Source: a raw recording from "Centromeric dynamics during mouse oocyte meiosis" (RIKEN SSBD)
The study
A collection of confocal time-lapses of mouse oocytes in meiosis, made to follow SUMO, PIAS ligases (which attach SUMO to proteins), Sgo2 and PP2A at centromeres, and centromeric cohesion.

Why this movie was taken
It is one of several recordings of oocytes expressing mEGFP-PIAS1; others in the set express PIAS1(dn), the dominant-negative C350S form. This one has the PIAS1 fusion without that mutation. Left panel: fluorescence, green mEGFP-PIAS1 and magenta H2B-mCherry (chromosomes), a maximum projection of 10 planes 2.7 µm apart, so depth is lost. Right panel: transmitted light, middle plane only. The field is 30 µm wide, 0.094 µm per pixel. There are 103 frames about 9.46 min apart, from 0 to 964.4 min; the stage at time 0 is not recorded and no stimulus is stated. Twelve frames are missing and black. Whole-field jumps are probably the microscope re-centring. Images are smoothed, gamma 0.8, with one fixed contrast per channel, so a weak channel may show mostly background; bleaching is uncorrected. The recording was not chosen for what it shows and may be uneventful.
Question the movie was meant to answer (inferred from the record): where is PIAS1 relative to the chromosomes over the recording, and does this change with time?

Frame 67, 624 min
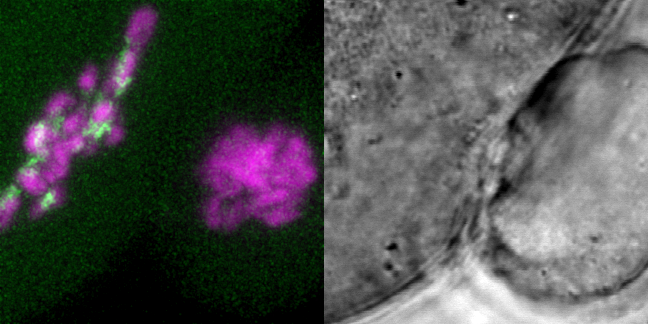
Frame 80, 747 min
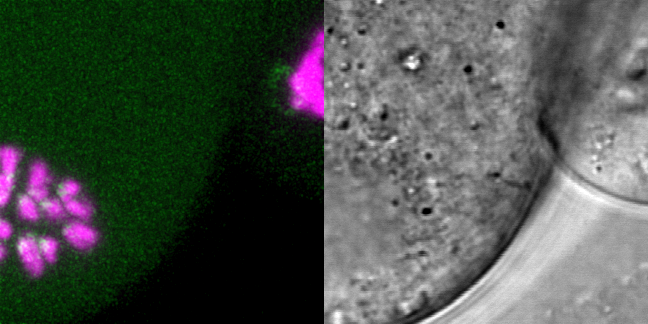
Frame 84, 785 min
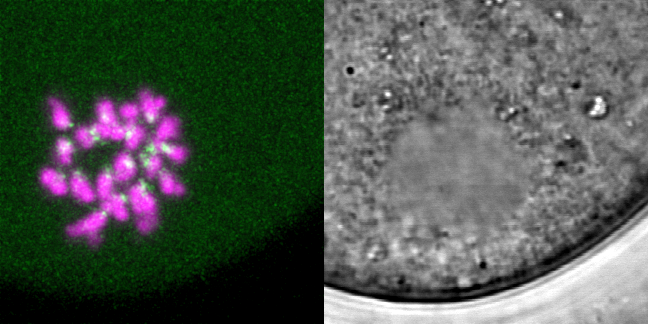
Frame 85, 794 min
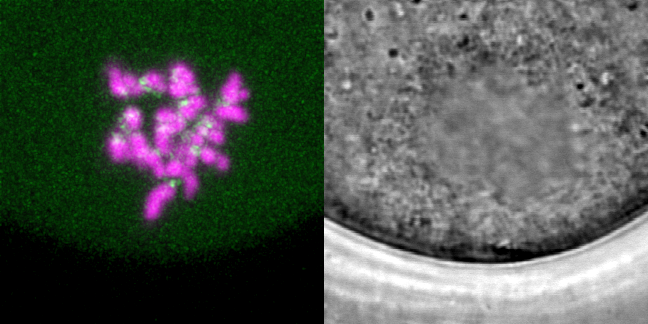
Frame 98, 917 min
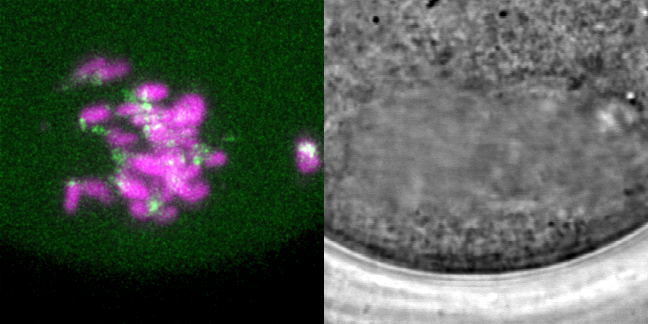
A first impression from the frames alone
PIAS1 foci form in two waves separated by a near-complete loss around 700 min. Seen: foci emerge at 577-586 min, peak near 605 min, are almost gone at 700 min, reappear from 709 min and by 964 min cover as much chromatin as at the first peak. The cytoplasmic pool rises throughout, so supply alone cannot explain the dip. H2B also dims at 643-700 min, so depth adds to it, but PIAS1 falls much more. The earlier comparison with two other dividing PIAS1 oocytes found the same order of events. Inference: binding may be switched by the cell cycle, with one phase at low Cdk1 and another in meiosis II; no Cdk1 reporter is present.

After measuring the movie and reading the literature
PIAS1 spots come, fade and return after division
In all three dividing mouse oocytes examined, spots of the normal SUMO ligase PIAS1 appeared on the chromosomes about an hour after the first meiotic division, lost roughly four fifths of their brightness, and partly built up again in the next few hours; two dividing oocytes with a catalytic-site mutant PIAS1 showed no spots.

What is untested comes first: there is no Cdk1 reporter, centromere marker or z-stack, so cause and exact site are inferred. What is seen is the order of events in 3 of 3 dividing wild-type PIAS1 oocytes.

In L9, PIAS1 forms no foci through meiosis I. After anaphase I the compact chromatin turns diffusely green, and discrete foci follow. Focus contrast, net of cytoplasmic noise, averages 0.29 before anaphase, 4.73 about an hour after, 1.68 in the dip and 3.51 late. L16 gives 0.51, 4.53, 1.25, 1.90 and L4 0.14, 2.55, 0.73, 1.43. Changing the mask threshold does not change this.

The wording needs narrowing. The lowest frames retain 14-24% of the peak, so the loss is large, not near-complete, and the late wave reaches 43-62% of the first. Only in L9's absolute brightness are the two equal, because the cytoplasm brightened.

Could the projection have made it? In L9, partly: H2B dims and blurs in the dip. In L16 and L4, no: H2B is as bright or brighter in the dip than at the peak, and the raw green shows foci fading and returning. Contrast peaks (+76 to +99 min) and troughs (+161 to +175 min) cluster relative to anaphase I, against the stated refutation. Recovery is less regular, from about +180 min in L9 to after +290 min in L4.

Controls: 2 of 2 dividing oocytes with the C350S mutant have chromosomal contrast no different from cytoplasmic noise at any stage, which excludes bleed-through and compaction and suggests a need for ligase activity, expression level permitting. The one oocyte that did not divide has no waves, but it does show a slow weak rise (0.06 to 0.46). That speaks against reading all of wave 2 as a meiosis II event; slow build-up or stress may supply a large share.

Best reading: a telophase I burst, release at M-phase re-entry and partial re-accumulation. A Cdk1 switch alone would explain the first two steps but not the third.

Novelty: the source is almost certainly Ding et al. 2018, cited in PMC12436617 for SUMO and PIAS maintaining cohesin after anaphase I. I could not open it; wave 1 is very probably its result and Fig S2C may plot the rest. The nearest paper opened, PMC6679583, shows SUMO and PIAS peaking after anaphase I and dropping in worm oocytes. What remains, not found in what I could read, is the partial return of PIAS1 in mouse meiosis II: reproducible in three oocytes of an overexpressed fusion, cause unknown.

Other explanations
1. Depth/projection. The left panel is a maximum projection of 10 planes, so chromosomes leaving the stack would dim foci and overlapping ones would raise them. For: L9 H2B drops at the dip. Against: L16 and L4 H2B do not drop from peak to dip; L16 dip and late plates have similar mask area (11008, 12614) and are plates in both periods. Sole cause 0.03; part of L9's depth, likely.
2. Chromatin compaction. For: diffuse green rises while chromatin is compact. Against: foci peak after decompaction, and equally compact dn chromatin has none. 0.04.
3. Bleed-through. Against: dn chromatin/cytoplasm about 1.0 with bright H2B. 0.02.
4. Wave 2 is slow build-up with rising expression or time, not a cell-cycle phase. For: gradual rise; the NON-dividing L5 also rises, net 0.06 to 0.46, so part of the late rise does not need division. Against: its rise is weak and has no dip or foci, and L4 cytoplasm is about equal at trough and late (0.189, 0.197). 0.35 for a large share of wave 2.
5. Stress from 10-16 h imaging or overexpression (PMC9194678: SUMO moves under proteotoxic stress). For: L9 has scattered chromosomes, L4 seems to reabsorb its polar body. Against: L16 keeps a normal plate. 0.2.
6. dn lacks foci because it is poorly expressed or mislocalised. Contrast is relative to each oocyte's own cytoplasm, but real levels and folding are unknown. 0.2.

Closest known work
Nearest opened: PMC6679583 (passages read): in C. elegans oocytes GFP::SUMO rises after anaphase I onset, peaks in early anaphase and drops sharply, GFP::GEI-17/PIAS being similar. Same: transient post-anaphase PIAS peak. Differs: worm, timescale of seconds, midbivalent/central spindle, no second wave in the passages read. Left as new against it: persistence to telophase, and the partial return of PIAS1 in meiosis II in mouse.
PMC6138424 (passages read): worm ring complexes lose UBC-9 and GEI-17 in anaphase I; rings also exist in meiosis II. Differs: ligase bound before anaphase and leaving at anaphase, opposite to here.
PMC12436617 (passages read): cites Ding 2018 for SUMO/PIAS maintaining cohesin after anaphase I; no PIAS1 kinetics found.
PMC11496499 (passages read): fixed mouse oocytes, SUMO-2/3 on chromosomes in MI, AI and MII; not PIAS1, no telophase-to-MII course.
PMC8206635 (passages read): review, SUMO2/3 at centromeres in mouse MI and MII.
PMC9194678 (passages read): PML and SUMO around chromosomes to MII; cites Ding 2018.
Ding et al. 2018 (no PMC id found, not opened): probably the same movies; would remove wave 1, and perhaps all, from the novelty.

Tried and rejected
Against my reading or limiting it: (a) foci at the dip stay above pre-anaphase level in 3 of 3 (window net 1.68, 1.25, 0.73 vs 0.29, 0.51, 0.14), so loss is not near-complete; (b) coverage and net contrast late are below the first wave in 3 of 3; (c) non-dividing L5 rises slowly, 0.06 to 0.46; (d) L4 coverage drifts up during its low (0.12-0.15), a diffuse chromatin rise; (e) recovery onset is not synchronous; (f) L16 first wave rests on few frames (21 missing), and one early frame is distorted by a bright cytoplasmic cap (net -1.07, background coverage 0.095 at frame 67); (g) raw dn L29 contrast rises to about 2.5 near +10 min, but the cytoplasm noise does the same and net is about 0, with nothing visible at 2.5x gain; (h) L4 is abnormal: frames 101-105 look like the former polar-body group back in the cytoplasm. Using only its own group, net contrast is 0.92 at frame 86 and 1.85 at frame 97, though that group is partly cut by the field edge.
Tried: depth, bleed-through, compaction, threshold choice as sole causes: rejected. L9 polar-body chromosomes lack foci (0.06-0.07 vs 0.21-0.58), so they cannot calibrate depth. No significance test: n = 3 oocytes.

